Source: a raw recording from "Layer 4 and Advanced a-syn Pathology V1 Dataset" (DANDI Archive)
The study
Alpha-synuclein preformed fibrils, which seed Lewy-like aggregates, were injected into mouse primary visual cortex (V1), and neuronal calcium was later imaged there in vivo: layer 4 at 3-6 months, and an advanced stage at 11-13 months in Thy1-jRGECO1a mice.

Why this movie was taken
It is one of many runs, spontaneous or with visual stimulation, collected to follow cortical activity. This is a spontaneous run in a live Thy1-jRGECO1a mouse 12 months after injection; the file does not say whether it received fibrils or was a control. Two-photon imaging shows jRGECO1a, a red calcium indicator in excitatory neurons that brightens when they fire; it does not label aggregates. Left: fluorescence, fixed contrast. Right: same field, rise above each pixel's 30th percentile in this clip (black 0%, white +34% dF/F); fine speckle is noise, embossed edges are tissue motion. The clip covers 59.6 s of a longer run (raw frames 1105-1704 of 3000, 10 Hz), 4 raw frames averaged per frame (0.4 s), rigidly aligned and smoothed in space and time, so brief events are blunted. Bleaching is not corrected. Spatial scale and depth are not given; the picture may be rotated or mirrored.

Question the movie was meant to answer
What spontaneous calcium activity, if any, do excitatory neurons in this V1 field show over this minute, and where and when?

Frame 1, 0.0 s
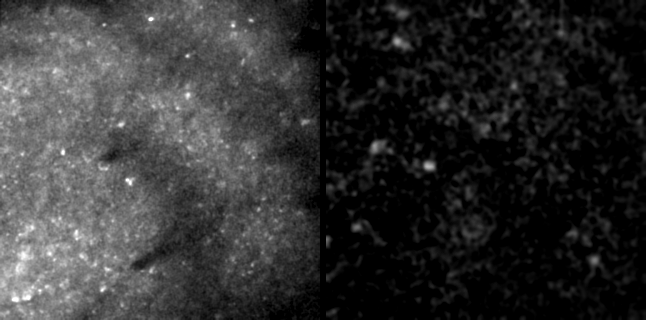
The tissue is primary visual cortex in a living mouse, where excitatory neurons exchange glutamate through dense local networks and long-range inputs. Spikes open voltage-gated calcium channels, calcium binds jRGECO1a, and the indicator brightens, then dims over hundreds of milliseconds as calcium is cleared. Without a visual stimulus, activity reflects internal drive and brain state. Alpha-synuclein aggregates can disturb synapses and excitability in other models, but this mouse's treatment is unknown and aggregates are unlabelled, so only calcium activity can be read here.

Most of the signal is a grainy haze, probably neuropil: intermingled dendrites and axons with few clearly outlined cell bodies. Elongated dark gaps are probably blood vessels or their shadows, which contain no indicator. The brightest puncta could be neurites, indicator accumulations or age-related lipofuscin, so their brightness alone does not show firing.

At this moment the network looks mostly quiet, with no field-wide rise. A few small, separate sites stand above their own baseline, consistent with sparse calcium elevations in processes or small parts of cells. The strongest lies beside a dark vessel-like gap, where slight tissue movement could mimic a rise; whether these sites decay like transients will help decide.

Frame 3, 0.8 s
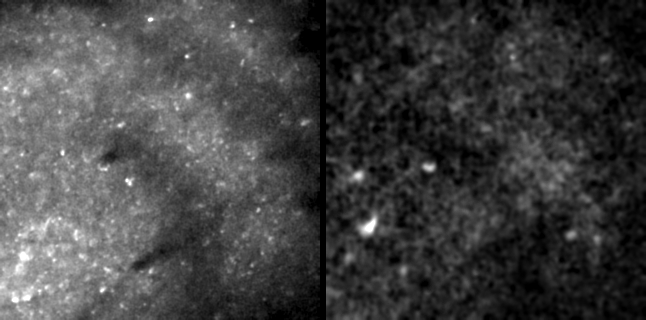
A few neurons or their processes are now raising calcium, while a weaker rise spreads through the neuropil, so the network is leaving the near-quiet state of the first frame. The clearest change is a compact site in the brighter tissue on the side away from the large dark flank: jRGECO1a there rises faintly by 0.4 s as a partial rim, then sharply by 0.8 s. That timing fits a short burst in a dendrite or part of a cell body, and a second nearby site appears by 0.8 s. The puncta shift slightly in shape, so tissue movement could contribute to both.

Across the vessel-like gaps, a broad patch of neuropil brightens from 0.4 s, probably summed low-level activity in many axons and dendrites, though a small focus change could look similar.

Two early sites have faded, as transients would. The vessel-side spot has not decayed, which favours movement or sustained signal over a single brief event.

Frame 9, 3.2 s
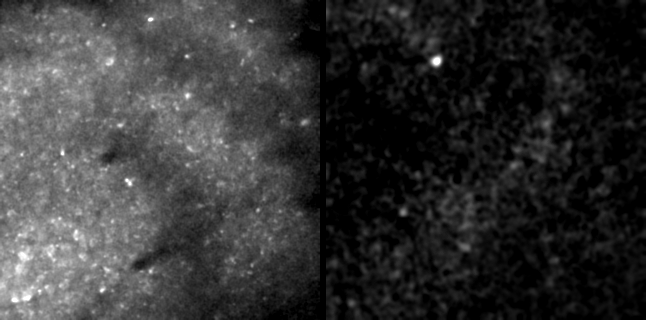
The network has passed a loosely synchronous rise and is settling back, leaving one site still active. Neuropil across the field stays about 6-7% above its baseline from 1.2 to 2.4 s, then falls quickly, as expected if a shared drive engages many axons and dendrites for over a second. Late in that period, across the vessel-like gaps, three compact spots rise together by 2.0 s, peak near 2.4 s and are almost gone by 3.2 s. Their shared time course fits branches of one dendrite crossing the plane, or neighbouring processes driven by common input. A corner site also reaches the display limit at 2.4 s and is gone by 3.6 s.

A separate patch of neuropil brightens at 2.0 s, and a sharp spot at its edge follows at 2.4 s. The patch fades while the spot stays bright through 3.2 s, so its calcium is probably sustained by continued firing or slow clearance in a small cell part or thick process. It also brightens in raw fluorescence.

The vessel-side spot decayed together with the other two earlier sites between 1.2 and 2.0 s. Such joint fading could be shared activity or a small focus shift.

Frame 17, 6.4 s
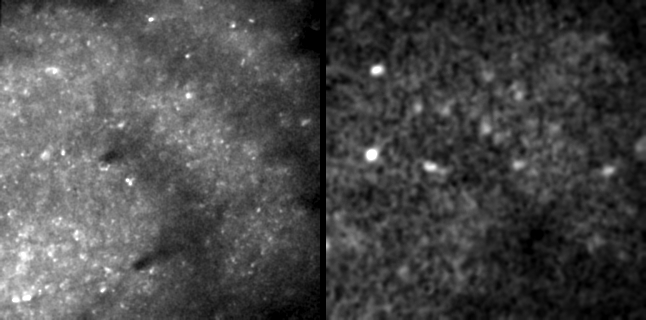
The network falls quiet, one site fires alone, and a much broader burst follows. The sustained spot loses about half of its signal between 3.2 and 3.6 s and is gone by 4.4 s. Such a quick fall fits firing that stopped better than slow clearance, though a focus shift could also end it abruptly.

Neuropil lifts only weakly near 4.4 s, by about 3%, then sinks to a low at 5.6 s. Against that falling background, one site across the vessel-like gaps rises at 5.2 s and peaks at 5.6 s with a raw spot, so it fires before any shared rise. It is already dimming at 6.0 s, when several distant sites join. By 6.4 s those sites peak and the neuropil rises across most of the field. This staggered recruitment fits shared excitatory drive or a change in brain state reaching many neurons, more than a single dendrite. The strongest sites also appear as new bright spots in raw fluorescence, supporting real calcium entry. The elongated site beside a gap is less certain, and slight focus movement could add to the field-wide rise.

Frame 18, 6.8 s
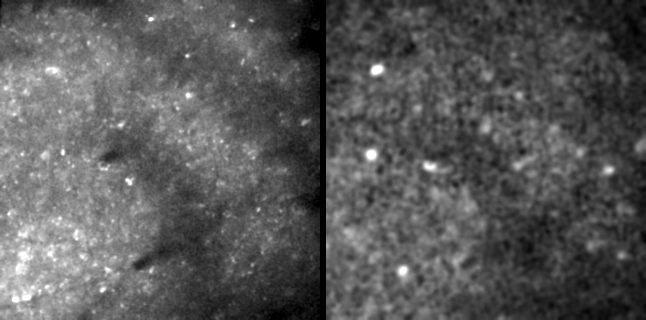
The burst is still recruiting new sites while some early participants drop out, so activity is shifting across the network rather than peaking everywhere at once. In the brighter tissue, a compact site that was only a faint patch at 6.4 s rises sharply by 6.8 s, as if a small dendrite or part of a cell had joined with its own firing. Temporal smoothing may account for part of that faint start.

Around it, the neuropil also rises, consistent with weak summed activity in many axons and dendrites, though a small focus change could contribute. Across the vessel-like gaps, several weaker sites fade.

The two strongest sites remain bright, the lower one slightly reduced. Continued firing or calcium still being cleared could both explain this. The elongated site beside the gap keeps its curved tail with little change, which fits a neurite but does not rule out a small tissue displacement.

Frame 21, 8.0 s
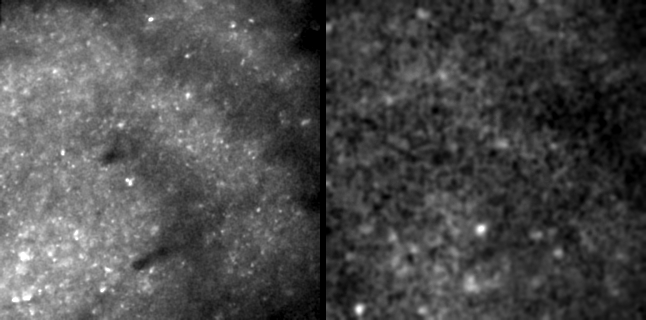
The shared drive reaches its peak at 7.2 s, with neuropil about 13% above its baseline, the strongest field-wide rise so far, even though the strongest early sites are already fading. By then one of the two strongest is almost gone, the other is dimming and the elongated site has lost about half its signal. Such a fast loss argues against slow calcium clearance and fits local firing that stopped while many weaker axons and dendrites were still being driven. The compact site recruited at 6.8 s outlasts them, weakening by 7.6 s and vanishing by 8.0 s. The neuropil rise is broad but largest in the lower field, including the brightest tissue.

Meanwhile, a site at the edge of the vessel-like gap rises at 7.2 s, peaks near 7.6 s and stays bright at 8.0 s. It also appears in raw fluorescence, supporting calcium entry. A weaker site across the gap rises and fades, and another lights up by 8.0 s in the brightest tissue.

Neuropil is still high at 7.6 s and drops clearly by 8.0 s, probably as shared drive wanes and leaves isolated firing.

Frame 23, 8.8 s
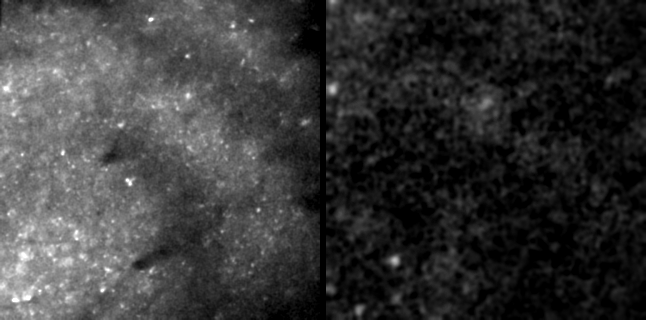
The shared rise has ended, and the network drops into a near-silent state with only a few sites still active. Neuropil signal falls across nearly the whole field by 8.4 s and further by 8.8 s, as expected if many axons and dendrites lose a common drive together. Some fine puncta also change shape by 8.8 s, so tissue movement or a focus shift may deepen the drop.

The vessel-edge site dims sharply by 8.4 s and is gone by 8.8 s. The site in the brightest tissue holds through 8.4 s, then fades, while a neighbour there appears at 8.4 s and weakens only slightly. These offset time courses fit separate processes firing briefly, rather than one shared event.

At 8.8 s, a diffuse patch with a small core rises in the brighter tissue beyond the vessel-like gaps, probably local neuropil activity. A compact site at the field border brightens too, but movement could contribute there.

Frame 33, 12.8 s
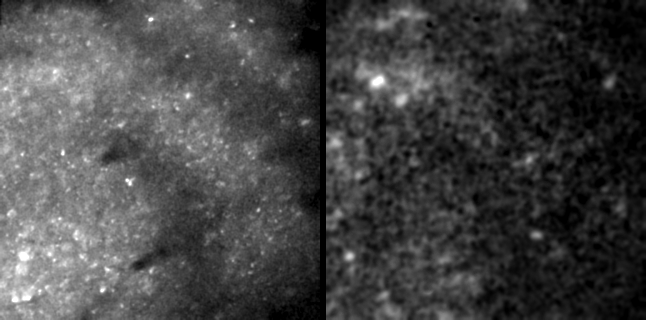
The network moves from sparse, independent firing into a new, broader rise. A compact site near the field border switches on between 8.8 and 9.2 s, stays near the display limit through 11.2 s, then fades stepwise until almost gone at 12.8 s. It also stands out in raw fluorescence as a filled, rounded spot, so probably a cell body or thick dendrite fired for about two seconds, then cleared its calcium as firing waned. It stays bright while the neuropil falls to a low at 10.8 s, so local firing does not need field-wide drive.

Beside the upper vessel-like gap, a process that was barely visible at 10.8 s peaks near 11.6 s and weakens from 12.0 s, a briefer transient.

Neuropil begins recovering by 11.6 s, and by 12.8 s it is raised widely, most strongly around two newly bright sites in the brighter tissue. Shared synaptic input probably recruits them. The vessel-like gaps keep their outlines while many fixed puncta dim by a few per cent, so a slight focus drift is possible but does not by itself account for the rise.

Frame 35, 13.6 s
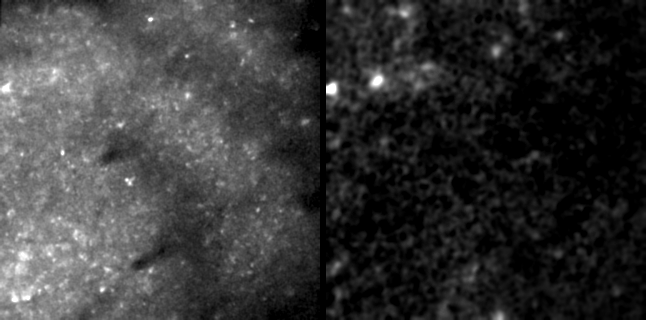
The broad rise collapses almost as soon as it forms, and activity contracts to a few local sources. Neuropil signal falls across most of the field by 13.2 s and further by 13.6 s, as if shared drive were withdrawn from many axons and dendrites. Fine puncta also soften or dim in raw fluorescence, so a focus shift probably contributes to both the brief rise and this fall.

The two sites that lit up together now separate: one is nearly gone by 13.2 s, while its neighbour stays strong through 13.6 s with a shrinking patch of active neuropil beside it. They therefore probably belong to different neurons or processes, the persistent one still firing.

As the neuropil quiets, a compact site at the field border appears at 13.2 s and reaches the display limit by 13.6 s. Its raw spot brightens too, favouring a burst of calcium entry, though tissue moving in at the border remains possible. Weaker distant sites also rise, consistent with sparse, independent firing.

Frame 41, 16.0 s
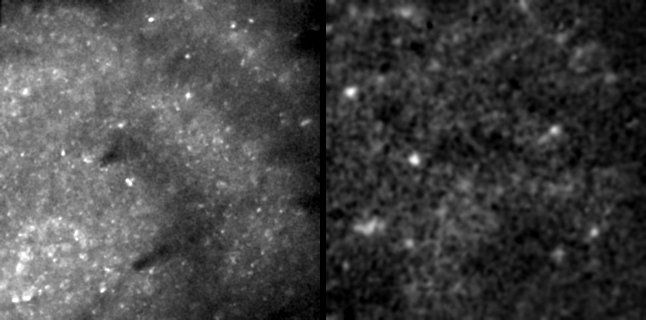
The network stays in sparse, independent firing, with different sites taking turns, until neuropil activity builds again. The border site and its neighbour both weaken by 14.4 s and fade further by 14.8 s, so their bursts have ended.

Across the vessel-like gaps, a compact site rises at 14.0 s, holds near the display limit from 14.4 to 15.6 s, then fades but is still visible at 16.0 s. A rounded raw spot appears with it, so a cell body or thick dendrite probably fired repeatedly for about a second. Another site in the brighter tissue peaks later, at 14.8-15.2 s, and is nearly gone by 16.0 s. An elongated patch in the brighter tissue lights up at 15.6 s.

Beside the upper gap, the process that fired at 11.6 s peaks again at 14.4 s, dims, then rises once more at 16.0 s, consistent with separate bursts, though vessel-edge movement could contribute.

Neuropil rises briefly near 14.0-14.4 s, dips at 14.8 s and is broadly raised by 15.6-16.0 s. Shared drive is probably returning. The lower gap keeps its outline, but fixed puncta brighten by about 4% against their surroundings, so a small shift of focus could add to the rise.

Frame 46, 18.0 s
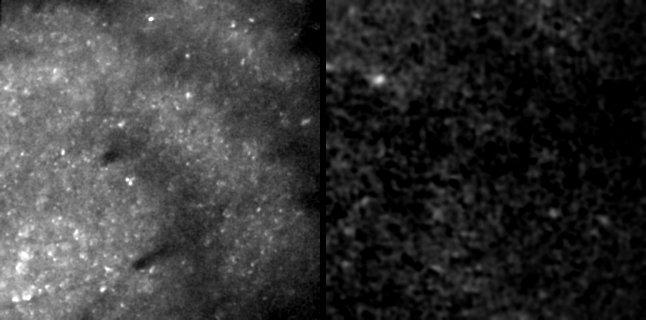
The returning drive recruits several widely separated neurons or processes almost together, and the network then relaxes to a moderate level rather than to full quiet. The site beside the upper gap, one across the gaps and a small one in the brighter tissue all peak near 16.4 s. A site near the border is also bright then, while an elongated patch is already fading, so the recruitment is only loosely synchronous.

The gap-side site stays near the display limit through 16.8 s, loses more than half its signal by 17.2 s and is gone by 18.0 s. Its raw spot disappears too, supporting real calcium entry that ended as firing stopped. The border site that fired at 13.6 s switches on again at 16.8 s and outlasts its fading neighbour until about 17.6 s, so a focus shift alone cannot explain the losses.

Neuropil darkens first along the upper field, lingers centrally through 17.2 s, then falls widely by 18.0 s, probably as shared drive wanes. The site that stayed active through the 13.6 s collapse rises again from 17.6 s and strengthens by 18.0 s, so it has once more fired without broad neuropil activity.

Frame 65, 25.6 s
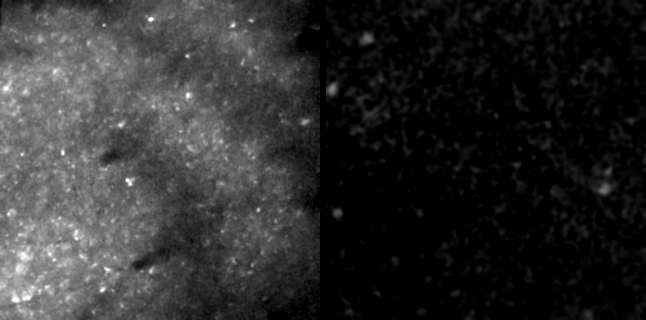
The network passes through two more shared rises, near 19.2 and 23.2 s, separated by lower activity, and then falls to its deepest low so far at 24.8-25.2 s. Each rise lifts neuropil across most of the field, by 5-6%, and recruits a few scattered sites, as if a fluctuating internal drive or brain state repeatedly engages many neurons. A focus shift may still add to the field-wide part.

The compact border site that fired at 9-12 s takes part in both. It rises modestly at 19.2 s, is silent by 21.6 s, then fires strongly from 22.4 s, when neuropil has barely begun to lift. It stays near its maximum from 22.8 to 23.6 s as a filled, rounded raw spot, outlasting the neuropil peak. This is probably a cell body or thick dendrite firing a sustained burst. It dims by 24.4 s and is essentially gone at 24.8-25.2 s, which fits calcium clearance once firing stops. A second site close to it is active over much the same period.

By 25.6 s the border site begins to rise again, and separate weak sites appear near the borders, so sparse activity resumes without broad neuropil recruitment.

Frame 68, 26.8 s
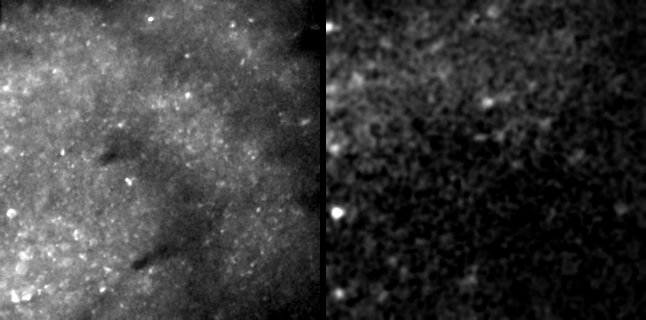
One neuron or thick process near the field border fires strongly ahead of a new shared rise. Its faint signal at 25.6 s jumps to the display limit by 26.0 s, while neuropil has only begun to lift. It peaks near 26.4 s and eases slightly by 26.8 s, with neuropil still climbing. A rounded raw spot brightens with it, supporting real calcium entry. It is the same site that fired around 23 s and fell silent at 25 s, so it has started a second burst within about three seconds.

Neuropil rises gradually through 26.4 s, then more strongly by 26.8 s, mainly in the tissue above the upper vessel-like gap and least around and beyond the gaps. Several compact sites join it at 26.8 s, while the earlier weak pair across the gaps has faded. Shared input is therefore probably engaging this region more than the rest, although a slight tilt in focus could look similar. This recovery shows that the recent low was not bleaching alone.

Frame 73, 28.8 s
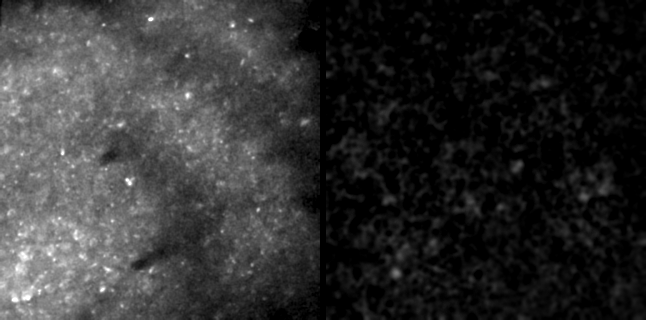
The regional rise becomes a loosely synchronous burst, then the network falls almost silent within about a second. Between 26.8 and 27.2 s, several separate neurons or processes above and beside the upper vessel-like gap brighten sharply. Among them is a second border site that reaches the display limit and gains a raw spot. They hold through 27.6 s, drop together by 28.0 s and are nearly gone by 28.4 s, which fits a brief shared drive followed by calcium clearance.

The neuron or process that fired first is already dimming at 27.6 s while these recruits stay bright, so it leads the burst and leaves it early. A focus shift alone would not produce that order.

Neuropil stays raised mainly above the upper gap through 27.6 s, then collapses. By 28.8 s a faint rise returns around and beyond the gaps while the upper tissue stays dark. Activity may be resuming elsewhere, but this reversed pattern would also fit a slight tilt in focus.

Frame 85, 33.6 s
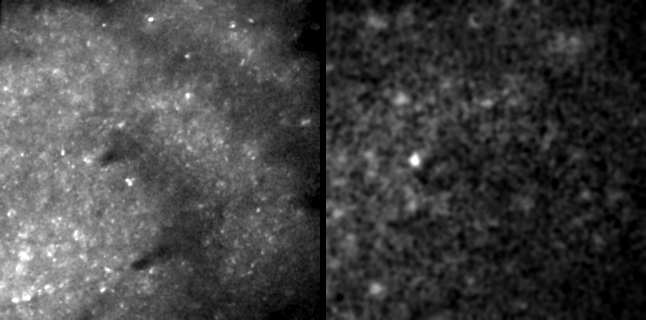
The network leaves its near-silence through sparse firing that passes between separate sites, and only later does a broader rise return. A compact site beyond the gaps peaks at 29.6 s, with a raw spot supporting calcium entry, has lost about half its signal by 30.4 s and is gone by 30.8 s. At 30.4 s a crescent-shaped site lights up at the upper gap's edge. It occupies the same place as the elongated site of the opening seconds and of 6.4 s, and is nearly lost by 31.2 s. Repeated returns to one arc fit brief bursts in a neurite that curves along the vessel, though a structure moving in and out of focus there could do the same. A pair near the upper border and a corner site follow at 31.2 s, then fade, while a weaker border site lasts into 33.6 s, probably with repeated firing.

Neuropil recovers faintly by 31.2 s, but the rise spreads across most of the field only by 33.6 s, strongest on the brighter-tissue side. A process or small cell part just beside the upper gap starts by 32.8 s and peaks near 33.2 s with a raw spot, before that spread. Its offset from the crescent suggests a different source, and it matches the process that fired at 11.6, 14.4 and 16.4 s. Shared drive is probably building again, though a focus shift may add to the wide rise.

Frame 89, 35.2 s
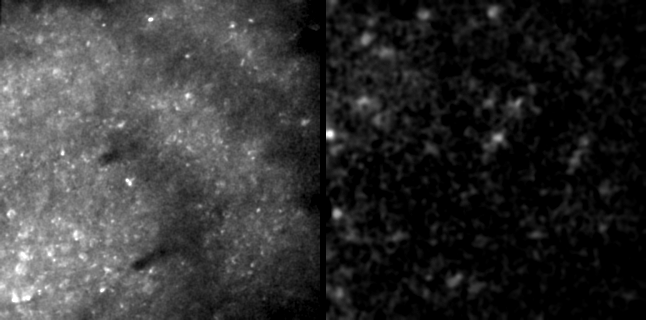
The shared rise plays out as a relay: early participants stop as others join, and the network then falls nearly silent. The process beside the upper gap, which led the rise, drops sharply by 34.0 s and is gone by 34.4 s, while neuropil is still climbing. Its firing therefore probably ended before the wider drive peaked, as with the early leader of the 27 s burst.

A compact site across the gap takes over at 34.0–34.4 s, then fades as a close neighbour peaks at 34.8 s. Several border sites and a pair in the far tissue switch on at 34.4 s, too scattered to be one dendrite.

Neuropil is strongest above the upper gap at 34.0–34.4 s, darkens first around and below it, then collapses nearly everywhere by 35.2 s. This repeats the earlier regional bias, but a recurring focus tilt could too. One border site stays at the display limit through 35.2 s, probably still firing after shared drive has waned, although tissue movement at the border could contribute.

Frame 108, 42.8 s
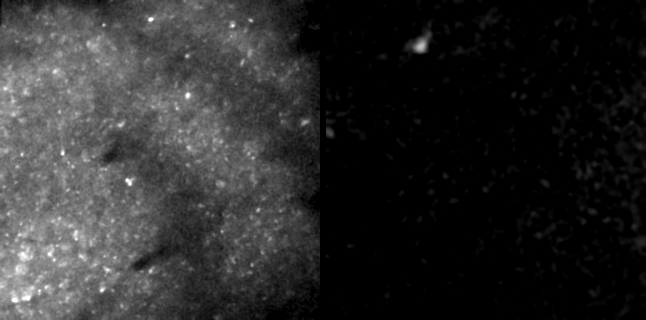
The network passes through two more shared rises, and one neuron near the field border fires in only the second. At 36.4 s neuropil lifts widely, most around and across the upper gap, where one compact site joins; both border sites active at 35.2 s are by then gone. After a quiet state at 37.6 s, the lower of those border sites exceeds the display limit at 39.2 s, weakens by 40.4 s and is lost by 41.6 s. A rounded raw spot appears and disappears with it, so a cell body or thick dendrite is probably bursting repeatedly.

Neuropil activity favours the brighter tissue at 39.2 s and the lower field at 40.4 s, when other scattered sites join. Drive may be moving between local networks, though changing focus tilt could mimic this.

By 42.8 s neuropil is nearly dark everywhere, perhaps partly from bleaching. One site near the upper border still rises, with a short tail and a faint raw patch, probably a neuron or thick process firing without shared drive.

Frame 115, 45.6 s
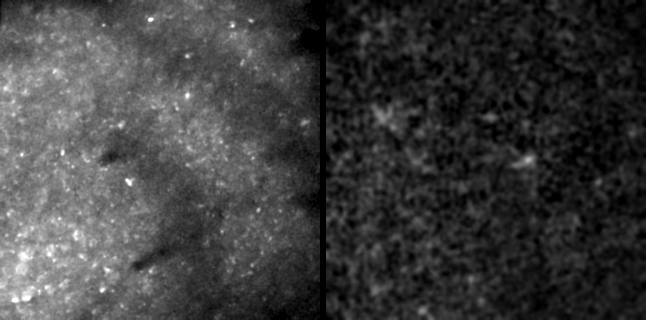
The lone neuron or process near the upper border stops firing, the network falls silent, and a local burst around the upper vessel-like gap then precedes a new field-wide rise. That border site is weaker at 43.2 s and gone by 43.6 s, fitting a short burst without shared drive. At 44.0 s almost nothing is active.

By 44.8 s, neuropil patches and small sites brighten beside the upper gap, with a small cluster across it, while the lower field stays dark. These strengthen by 45.2 s as neuropil begins rising elsewhere. By 45.6 s most have weakened although the neuropil is higher and more even, and an elongated site beyond the gap, faint at 45.2 s, has taken over at the place that also fired at 36.4 s. This again suggests a relay: local inputs engage first, then drive spreads, perhaps through recurrent connections or a change in brain state.

The late site lacks a clear raw spot. Fixed puncta gain about 5% in contrast from the silent 44.4 s to 45.6 s instead of dimming, so the tissue is not losing focus, although a small shift into sharper focus could add to the rise.

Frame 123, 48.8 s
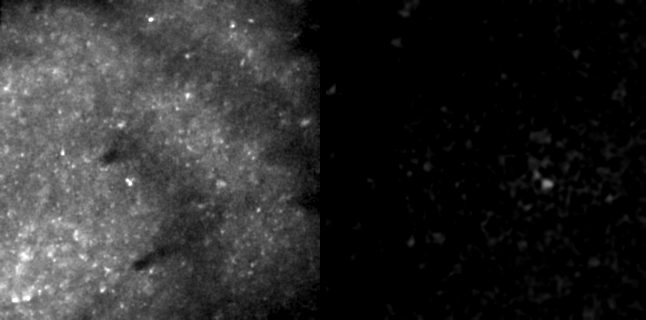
The shared rise ebbs, rebounds once and then collapses, leaving one neuron or thick process firing almost alone. At 46.0 s neuropil is nearly 5% above its baseline and the elongated site beyond the upper gap sharpens into a compact spot at the display limit, with a smaller neighbour and a site near the upper border. By 46.8 s the neighbour is gone, the main spot is much weaker and neuropil has dropped to under 2%; only a trace of the spot is left at 47.2 s, consistent with a short burst followed by calcium clearance.

Neuropil then rises again to almost 4% at 47.6-48.0 s, now mostly around, across and below the gaps while the upper field goes dark, and with few strong compact sites. Drive may return to a different local network, but fixed puncta lose contrast as this happens, so a changing focus tilt could produce part of the reversal. By 48.8 s this rise has collapsed to more than 3% below baseline.

At that low, a compact site lights up across the gaps with a rounded raw spot, at the place that fired at 29.6 s and offset from the 46 s spot. This again points to real local firing, probably by a cell body or thick dendrite, without field-wide drive.

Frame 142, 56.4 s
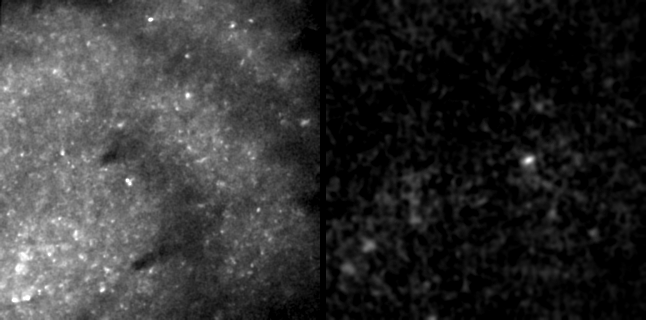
The network goes through one more shared burst, falls nearly silent, and begins another rise as a site across the upper vessel-like gap fires. The lone site from 48.8 s leads this burst: it reaches the display limit at 49.2 s, with neuropil still near its floor, and is almost gone by 50.0 s, when neuropil is raised almost everywhere. Three separate sites across the gap exceed or approach the display limit between 49.6 and 50.4 s, and others join near the border, as if common drive reached many neurons. Two have faded by 51.2 s, but the third holds through 50.8 s and is still dimming at 51.2 s, so they end separately.

Neuropil stays active longest in the brighter tissue, retreating to its lower part by 52.8 s, and is almost dark by 54.0 s. Drive probably wanes unevenly, though a focus tilt could contribute.

A faint site across the gap at 54.0 s strengthens by 54.8-55.2 s and is gone by 56.4 s, when its neighbour is bright. That neighbour occupies the same place as one of the 50.0 s sites and shows a short raw streak, so one process probably fired in both episodes. Neuropil recovers with it, mainly in the lower field.

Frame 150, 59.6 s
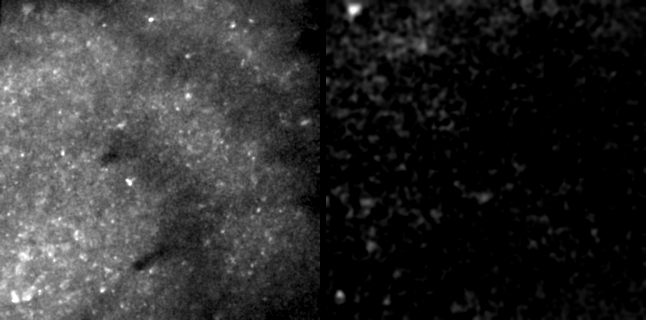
The process across the upper gap peaks together with the shared drive and declines as that drive wanes, so here it joins the rise and does not clearly lead it. It reaches its maximum at 56.8 s with a clear raw streak, the same moment that neuropil peaks at about 2% above its baseline, a weak rise. It is about half as strong by 57.6 s and nearly gone by 58.0 s. The upper field has gone dark by 57.6 s, before the process itself is silent, while neuropil stays raised in the lower field. This fits a brief burst in one process within common input, with a changing focus tilt as an alternative for the regional difference.

Drive then wanes through 58.4 s to a quiet state at 59.2 s, when a small site near the lower border and an elongated one between the gaps stand almost alone; both then weaken. By 59.6 s a site near the upper border, faint at 59.2 s, reaches the display limit with a rounded raw patch, probably a cell body beginning to fire, although the clip ends before any decay can confirm it. Neuropil returns around it and through the upper brighter tissue, so activity ends the clip on the opposite side, though a focus tilt could exaggerate that reversal.

